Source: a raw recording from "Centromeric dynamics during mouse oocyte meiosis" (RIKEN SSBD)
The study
The collection holds confocal time-lapses of mouse oocytes in meiosis, on SUMO, PIAS ligases, Sgo2 and PP2A at centromeres, and on centromeric cohesion.

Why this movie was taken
It is one of several recordings of oocytes expressing a dominant-negative PIAS tethered to kinetochores through a Rec8 fragment fused to CENP-C. Here the fragment is, by its name, non-cleavable (nc; "mut" in the file name); companion movies use a version named as cleavable. Left panel: green is mNeonGreen on the fusion, magenta is H2B-mCherry (chromosomes), as a maximum projection of 10 planes 2.6 µm apart, so depth is lost. Right panel: transmitted light, middle plane only. The field is 30 µm wide, 0.119 µm per pixel. There are 161 frames about 5.86 min apart, from 0 to 937.1 min; the stage at the first frame is not recorded. Two frames are missing and black. Whole-field jumps are probably microscope re-centring. Contrast is fixed for each channel, so a weak channel may show mostly background; bleaching is uncorrected.
Question the movie was meant to answer (inferred from the record): where is the tethered fusion over time, and how do the chromosomes behave in an oocyte expressing it?

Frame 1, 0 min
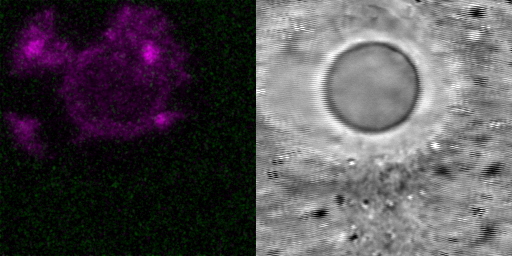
This is a fully grown mouse oocyte still in prophase I arrest, its intact nucleus (the germinal vesicle) holding a large, smooth nucleolus about 11 µm across. H2B-mCherry shows the chromatin as a faint shell around that nucleolus, with decondensed patches further out, so the arrangement resembles the "surrounded nucleolus" state, which in other studies marks oocytes competent to resume meiosis. The brightest H2B spots, some against the nucleolus, are probably chromocentres, where pericentromeric heterochromatin clusters. Granular cytoplasm lies outside the clear nucleoplasm.

Normally, Cdk1 activation breaks down the nuclear envelope, the bivalents condense and a spindle captures their kinetochores. Separase then cleaves Rec8 along the arms so homologues part, while Sgo2-PP2A protects centromeric Rec8 and keeps sister chromatids joined until meiosis II. PIAS ligases attach SUMO to target proteins, and the fusion brings a dominant-negative PIAS to kinetochores through CENP-C. Its Rec8 piece, apparently resistant to separase, should stop that enzyme from releasing the PIAS portion at anaphase, so the experiment can ask whether persistent local interference disturbs the chromosomes.

The mNeonGreen channel shows no centromeric foci above noise, so kinetochore tethering is not yet demonstrated. Its weak haze is clearly dimmer in the nucleus than in the surrounding cytoplasm. The envelope may be keeping the fusion in the cytoplasm, although cytoplasmic autofluorescence could give a similar pattern.

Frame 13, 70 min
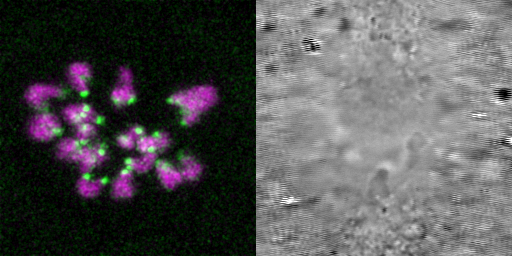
The oocyte has resumed meiosis: its nuclear envelope broke down between 12 and 23 min, when the nuclear boundary faded and the large nucleolus shrank to a remnant a few micrometres wide, presumably under rising Cdk1 activity. The chromatin collapsed into dense clumps, then individualised into compact bodies by 59-70 min, probably bivalents, although some still overlap in projection.

The fusion now reaches the centromeres, faintly at 23 min, as distinct foci by 29-35 min and sharper by 47 min. Many foci sit at chromosome edges, some in pairs on one body, as expected for the homologous centromeres of a bivalent of telocentric mouse chromosomes. This supports CENP-C-directed tethering. The mNeonGreen haze, kept out of the nucleus until 12 min, had partly filled it by 18 min and matched the cytoplasm by 23 min, just before the foci formed. Envelope breakdown therefore probably admitted a soluble cytoplasmic pool of fusion, though continuing translation or centromere compaction could also contribute.

By 70 min the chromosomes have spread apart, many peripheral ones with foci facing inward. In other studies, early prometaphase bivalents array around a growing microtubule mass; an unlabelled one probably occupies this granule-poor zone. Chromosome entry into prometaphase shows no obvious block.

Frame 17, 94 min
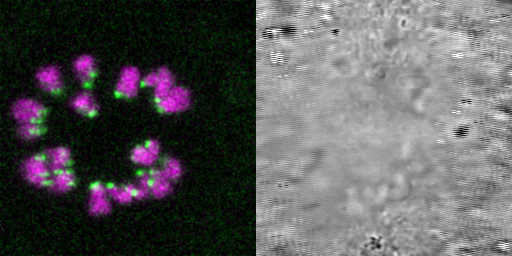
The chromosomes are being rearranged from a scattered cluster into a ring about 20 µm across, which resembles the prometaphase belt described in other mouse oocytes. Bodies in the middle moved outward between 76 and 88 min, and by 94 min they enclose a chromatin-free centre, although one or two still project inward and gaps remain.

The fusion stays on the centromeres, and many foci line the inner faces while chromosome arms point outward. This orientation fits kinetochores contacting the surface of a central microtubule mass, with motors and microtubule growth pushing arms away; both are inferred, since tubulin is unlabelled. In projection, a ring could be a belt seen end-on or the outline of a hollow shell.

Several bivalents carry both foci on the same inner side, as on the upper one at 82 min. Stretched, bioriented homologues are not evident, although an end-on view could hide them. The fusion does not visibly prevent this early arrangement.

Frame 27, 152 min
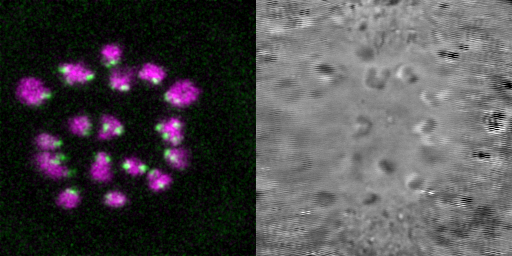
The bivalents remain in a prolonged prometaphase arrangement, held around a central zone about 135 min after envelope breakdown. From 94 to 141 min the belt-like ring persists, but crowded groups loosen into more evenly spaced bodies, probably as kinetochore-microtubule contacts and arm-pushing forces keep repositioning them. One left-side bivalent moves inward by 123-135 min, and by 152 min several lie inside the ring. Two of these inner bodies are also resolved in the middle transmitted-light plane, alongside peripheral ones, which favours a belt seen roughly end-on over a hollow shell.

The fusion stays as discrete centromeric foci, most still facing inward. At 152 min an upper-left and a lower inner bivalent carry foci at opposite ends, perhaps early stretching of homologues toward opposite poles, although rotation or overlap could look similar. About 17 bodies are distinguishable, consistent with 20 still-joined bivalents with some overlapping. No aligned plate has formed, which at this stage does not imply a defect.

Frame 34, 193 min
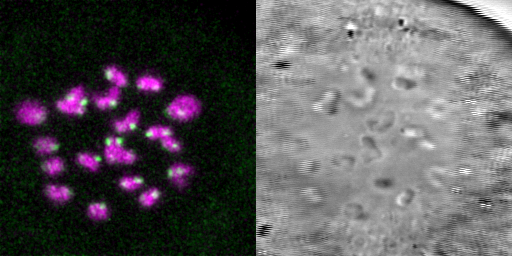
The bivalents are becoming oriented along one common axis as they leave the hollow ring and occupy its interior, nearly three hours after envelope breakdown. Until about 146 min the lines joining the two fusion foci of each bivalent pointed in no shared direction; between 158 and 170 min they turn nearly parallel, and through 193 min most run left to right across the cluster. This is what homologues would do once microtubules pull them toward two opposite poles, so the unlabelled spindle has probably become bipolar. In other mouse oocytes, KIF11 sorts a spherical microtubule mass into two poles, and chromosomes entering the inner region stretch earlier than outer ones (PMC12457643).

At 158-164 min the left inner bivalent rejoins the rim, so movement runs both ways, but from 176 min several bodies occupy the middle and stay there. One small inner bivalent repeatedly shows foci at opposite ends, while its larger neighbour shows both on one side at 158, 176 and 193 min, so attachments probably still differ between bivalents. About 19 bodies are distinguishable at 176 and 193 min, supporting 20 intact bivalents. The fusion remains on the centromeres.

The oocyte edge enters near the chromosomes, but drift or re-centring could explain this as readily as spindle migration.

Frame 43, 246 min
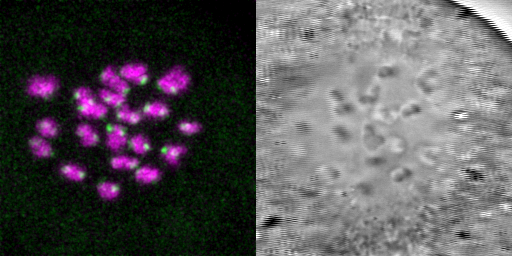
The bivalents keep a common axis through this part of prometaphase, nearly four hours after envelope breakdown, but the oocyte is still repositioning them and no clear plate has formed. Most foci pairs stay roughly parallel, and their axis turns by about 25° between 211 and 246 min, as if the unlabelled spindle or the whole oocyte rotated. Meanwhile the bivalents spread through the former hollow: crowded bodies near the middle separate, and the linked pair on the right folds side by side at 199 min, reopens by 223 min and lies as two separate bodies by 246 min. Such rearrangements suggest attachments and pushing forces still being renegotiated.

About 20 bodies are now distinguishable, strengthening the case for 20 intact bivalents.

The fusion stays at centromeres. Several bivalents, including the small lower inner one, often lie flat with foci at opposite ends, whereas the larger central one usually shows both on the same side. In a plate seen exactly end-on, bioriented homologues would mostly overlap in projection, so parallel, visibly separated foci fit a tilted spindle better, with biorientation complete on some bivalents and probably unfinished on others. A PIAS effect cannot be inferred without a control.

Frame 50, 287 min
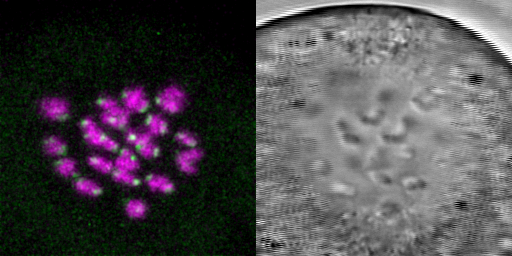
The bivalents remain oriented along their shared axis and are now being stretched further, although no narrow plate has formed. From 275 to 287 min most foci pairs lie nearly parallel, their axis tilting from close to left-right to more steeply downward, and many bodies in the lower half and along the left of centre are visibly elongated. At 287 min the two foci of a bivalent lie about 2.1 µm apart in projection, against about 1.6 µm on average between 170 and 246 min. Homologous kinetochores are probably under growing pull toward opposite poles, though rotation of the spindle toward the imaging plane would lengthen them too.

The bivalents still spread over about 20 µm along this axis. That could mean incomplete congression, or a plate on a steeply tilted spindle projected as a broad oval.

The central bivalent is less settled: its foci sit together on its upper side through 258-269 min, then shift between frames, suggesting changing attachments or overlap.

Homologues remain joined, with about 20 bodies resolved at 269 min, and the fusion stays centromeric. The cluster stays roughly 8-10 µm from the cortex, so the oocyte shows no clear spindle migration.

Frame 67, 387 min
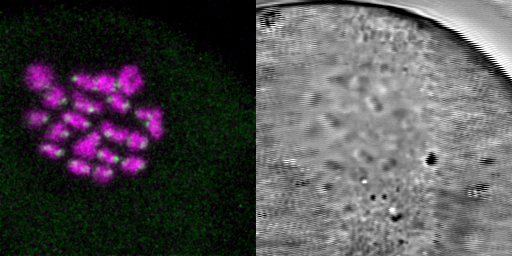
The bivalents are stretched along their shared axis and then draw closer together, as expected if bioriented homologues are gathering toward an equator. Through 287-357 min the two fusion foci of a bivalent lie on average about 1.9 µm apart in projection, longer than in earlier prometaphase. Their common direction is kept with brief scatter, most clearly around 340 and 381 min, so orientation still fluctuates. The cluster's spread along the axis stays near 20 µm until 346 min and is about 18 µm by 369-387 min. The central bivalents settle last: they crowd at 305 min and their foci stay bunched between them through 369 min, but by 387 min most bodies there are separate.

No narrow plate is seen. In two companion oocytes viewed more from the side, the foci of a bivalent project about 2.4-2.5 µm apart; the shorter distance here, and the broad oval of separate bodies, fit a spindle tilted toward the viewer, so the lack of a narrow plate need not mean a congression defect.

Six hours after envelope breakdown, no homologues have visibly separated, so anaphase I has not begun. The fusion remains centromeric. Its foci have faded gradually since about 150 min while H2B has not, and companion oocytes with either version of the fragment fade similarly, so bleaching or turnover is likelier than separase-dependent loss. The cluster shows no clear movement towards the cortex.

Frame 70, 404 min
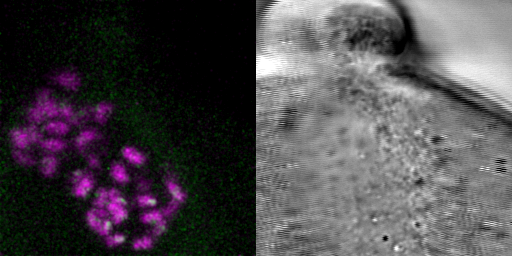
The oocyte has entered anaphase I, about 6.3 hours after envelope breakdown. At 392 min the chromosomes are still mostly bivalent-sized; by 398 min they are more numerous, smaller bodies, as expected if separase has cleaved arm Rec8 and released homologues. By 404 min two sets lie about 12 µm apart, presumably drawn toward opposite spindle poles. A few bodies between them could be laggards or overlap in depth.

The sets overlapped at 398 min, and the upper-left one is now dimmer in H2B, probably because it lies at another depth. This favours the tilted-spindle reading, so the broad oval may have concealed a plate.

The fusion remains on separated chromosomes, most clearly in the lower-right set, consistent with separase resistance. Homologue separation is therefore not blocked, though its accuracy is unproven.

The cortex abruptly throws out a large bulge near the upper-left set. It may be the nascent polar body, but no chromosomes are visible inside it yet.

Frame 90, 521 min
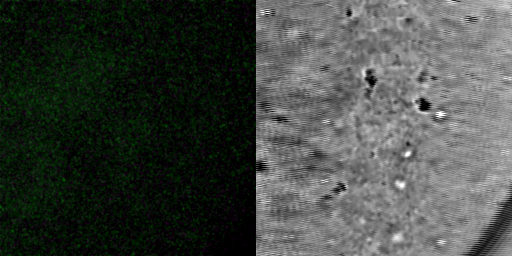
The separated chromosomes gather into a tight mass late in anaphase I or in telophase I. The one set left in view is about 14 by 10 µm at 410 min and a bar of about 12.5 by 7 µm at 416 min; by 422 min it is a dense clump, cut off by the field edge, whose chromosomes are hard to resolve. Poleward pulling on a narrowing spindle probably packs them together, although viewing angle could contribute.

This is probably the set kept in the egg. At 410 min its fusion foci sit on the side of the chromosomes facing away from the cortical bulge, as on the lower set at 404 min, so its centromeres lead toward the inner pole; by 416-422 min it lies in granular cytoplasm, well below the surface. The other set has left view, presumably toward the nascent polar body.

Fusion foci stay as bright at 410 min as before anaphase and, though weaker, are still present at 422 min, about 20 min after homologues parted. In three companion oocytes carrying the cleavable fragment, foci sank close to background within roughly 6-30 min of separation and returned about an hour later. Retention here therefore fits separase resistance, although depth also affects brightness and only one oocyte is judged.

Afterwards the field samples mostly chromosome-free cytoplasm: only a sliver of H2B returns at 469-492 min, and another stretch of cortex enters by 521 min. The oocyte has shifted relative to the field, so this loss does not mean chromatin or fusion degradation. Polar body completion and meiosis II entry cannot be judged.

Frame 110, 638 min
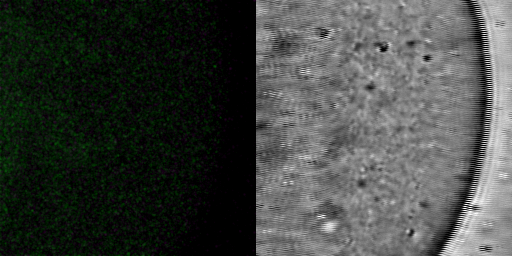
The oocyte's chromosomes remain outside the field, so this interval gives no direct view of meiosis II entry or of what the tethered fusion does there. Four hours after homologues separated, an unperturbed mouse oocyte would usually have rebuilt a spindle and be arrested in metaphase II, but neither that nor premature sister separation can be tested here.

What remains is intact cytoplasm under a smooth, rounded cortex, with no bulge or furrow in this stretch. Granules are rearranged from one frame to the next, as expected if the cytoplasm is still being stirred, though refocusing and drift would also reshuffle them. The cortex enters further by 580 min, and its later small shifts go both ways, so they probably reflect cell or stage movement rather than shrinkage.

A weak, unstructured mNeonGreen haze fills the cytoplasm and fades near the cell edge. It probably includes fusion not bound to centromeres, because the haze was kept out of the nucleus before envelope breakdown and filled that still granule-free space afterwards; autofluorescence could add to it.

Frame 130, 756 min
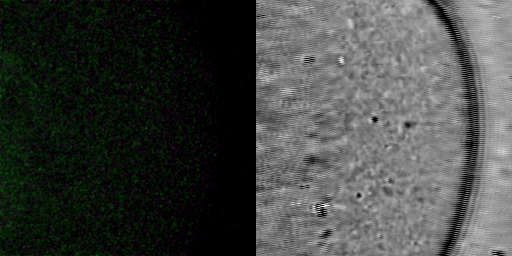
The visible part of the oocyte stays structurally stable about six hours after homologues separated. Its cortex remains smooth and rounded, without blebbing, fragmentation or a furrow, so nothing here suggests that the cell is dying or dividing again. The edge tilts at 697 min, then returns, and its sharpness varies, which fits small cell movements and focus changes better than contraction.

The granules occupy new positions at each time point, compatible with continued actin- or motor-driven stirring, but sampling is too sparse to follow a flow. The faint mNeonGreen-channel haze persists without centromeric foci. Its fading toward the edge is what a diffuse signal would do where the rounded cell is thinner, so it does not by itself indicate exclusion from the cortex or separate free fusion from autofluorescence.

No H2B-marked chromosomes return, leaving metaphase II arrest, sister cohesion and long-term centromeric retention of the fusion untested.

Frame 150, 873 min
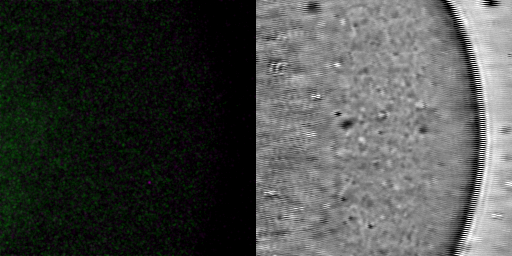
The oocyte remains intact and shows no new cell-cycle event about eight hours after its homologues separated. Its cortex stays smoothly curved with no bulge, furrow or blebs. The edge shifts outward until about 832-855 min and partly back by 873 min, so there is no sustained swelling or shrinkage, and small cell or stage movements are enough to explain it.

Larger granules or vesicles come and go within the finely granular cytoplasm, so organelles are probably still being moved, although focus changes could also make them appear and vanish. Fewer coarse granules show in the few micrometres beneath the membrane. An actin-rich cortex could exclude them, but refraction at the cell's curved edge could also hide them.

The mNeonGreen-channel haze is patchily stronger toward the cell interior, without centromeric foci. Greater cell thickness there, or out-of-focus signal, could explain this. With no H2B-marked chromosomes in view, metaphase II arrest and sister cohesion remain untested.

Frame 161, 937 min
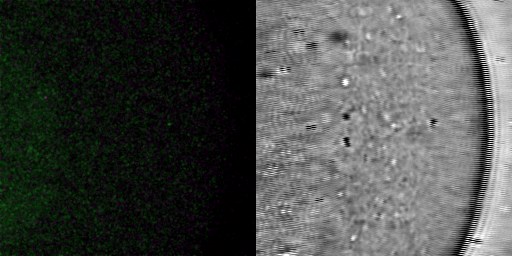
The oocyte ends the recording intact and without a visible cell-cycle event, about nine hours after its homologues separated. The cortex tilts at 884 min and swings back by 937 min while staying smooth, which fits slight rolling or drift of the cell. Individual granules differ from frame to frame, so the cytoplasm is probably still mobile, and the mNeonGreen-channel haze only shifts in patchiness at noise level. No H2B-marked chromosomes return, so metaphase II arrest and sister cohesion were never tested here.

Overall, this oocyte resumed meiosis, loaded the fusion onto centromeres once its nucleus opened, aligned its bivalents along one axis from about 2.5 hours later, and separated homologues about 6.3 hours after envelope breakdown with the fusion still attached. The order of parts in the fusion's name puts mNeonGreen and PIAS on one side of the Rec8 fragment and CENP-C on the other, so cleavage should strip the fluorescence from centromeres. Companion oocytes with the cleavable fragment did lose most of their foci at anaphase I, which supports separase resistance here, though the construct map was not seen and only one oocyte is judged. Any effect of the dominant-negative PIAS still needs oocytes without it.

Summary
A mouse oocyte leaves prophase arrest when Cdk1 activity, inferred here, dismantles its nucleus. Microtubules then orient bivalents until separase cleaves arm Rec8 and homologues part. This oocyte began with an intact nucleus and H2B-marked chromatin around a large nucleolus (0 min). Its envelope broke down at 12-23 min, the mNeonGreen haze filled the former nucleus, and the fusion formed distinct centromeric foci by 29-35 min. Compact bodies individualised by 59-70 min, formed a ring by 94 min, then filled its interior between about 152 and 246 min, when about 20 bodies could be counted. From 158-170 min most bivalents' foci pairs lined up along one axis, probably as the spindle became bipolar; the pairs stretched further around 287-357 min and the cluster tightened by 369-387 min. Homologues separated at 398-404 min, about 6.3 hours after envelope breakdown, while the cortex bulged nearby. One set, probably the egg's, compacted and still carried foci at 422 min. The chromosomes then left the field; the visible cytoplasm and cortex stayed intact to 937 min.

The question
The movie answers partly. The fusion shows no foci before envelope breakdown (0 min), marks centromeres from about 29 min through prometaphase (152, 387 min), and remains on separated chromosomes at 404-422 min. The chromosomes condense, form a belt, orient along a common axis and separate in anaphase I, so the fusion does not prevent these steps. A narrow plate was never clear, probably because the spindle was tilted toward the viewer, and a few bodies between the separating sets at 404 min could be laggards or overlap in depth. In three companion oocytes with the cleavable fragment, foci sank close to background soon after separation, so retention here fits Rec8 cleavage resistance. Segregation accuracy, polar body completion, metaphase II and sister cohesion remain unanswered, and a PIAS effect cannot be judged without oocytes lacking the dominant-negative PIAS.

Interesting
1. The mNeonGreen haze is dimmer in the nucleus than in the cytoplasm before envelope breakdown, fills that space by 23 min, and foci follow at once. The same exclusion appears in five companion oocytes. The nucleus probably shuts the fusion out; confidence is moderate, since cytoplasmic autofluorescence or later centromere maturation could contribute. Adding a nuclear localisation signal, or holding expressing oocytes in prophase arrest, would test this.

2. Cleavable-fragment companions lost most of their foci after homologues separated, but weaker foci returned about an hour later. Fresh or uncleaved fusion may bind again once separase is inhibited. Confidence is moderate in the pattern, low in the cause, because depth and chromosome compaction also change brightness. Three-dimensional intensity measurements, with protein synthesis blocked after anaphase, would test it.

3. Most foci pairs took up a common axis within about 20 min (152-170 min), yet some neighbours kept both foci on one side until 269 min. Attachments may mature at different rates; in other mouse oocytes chromosomes entering the inner spindle stretch earlier (PMC12457643). Confidence is high for the shared axis, moderate for the differences and low about their cause. Three-dimensional kinetochore tracking with labelled tubulin, compared with control oocytes, would tell.

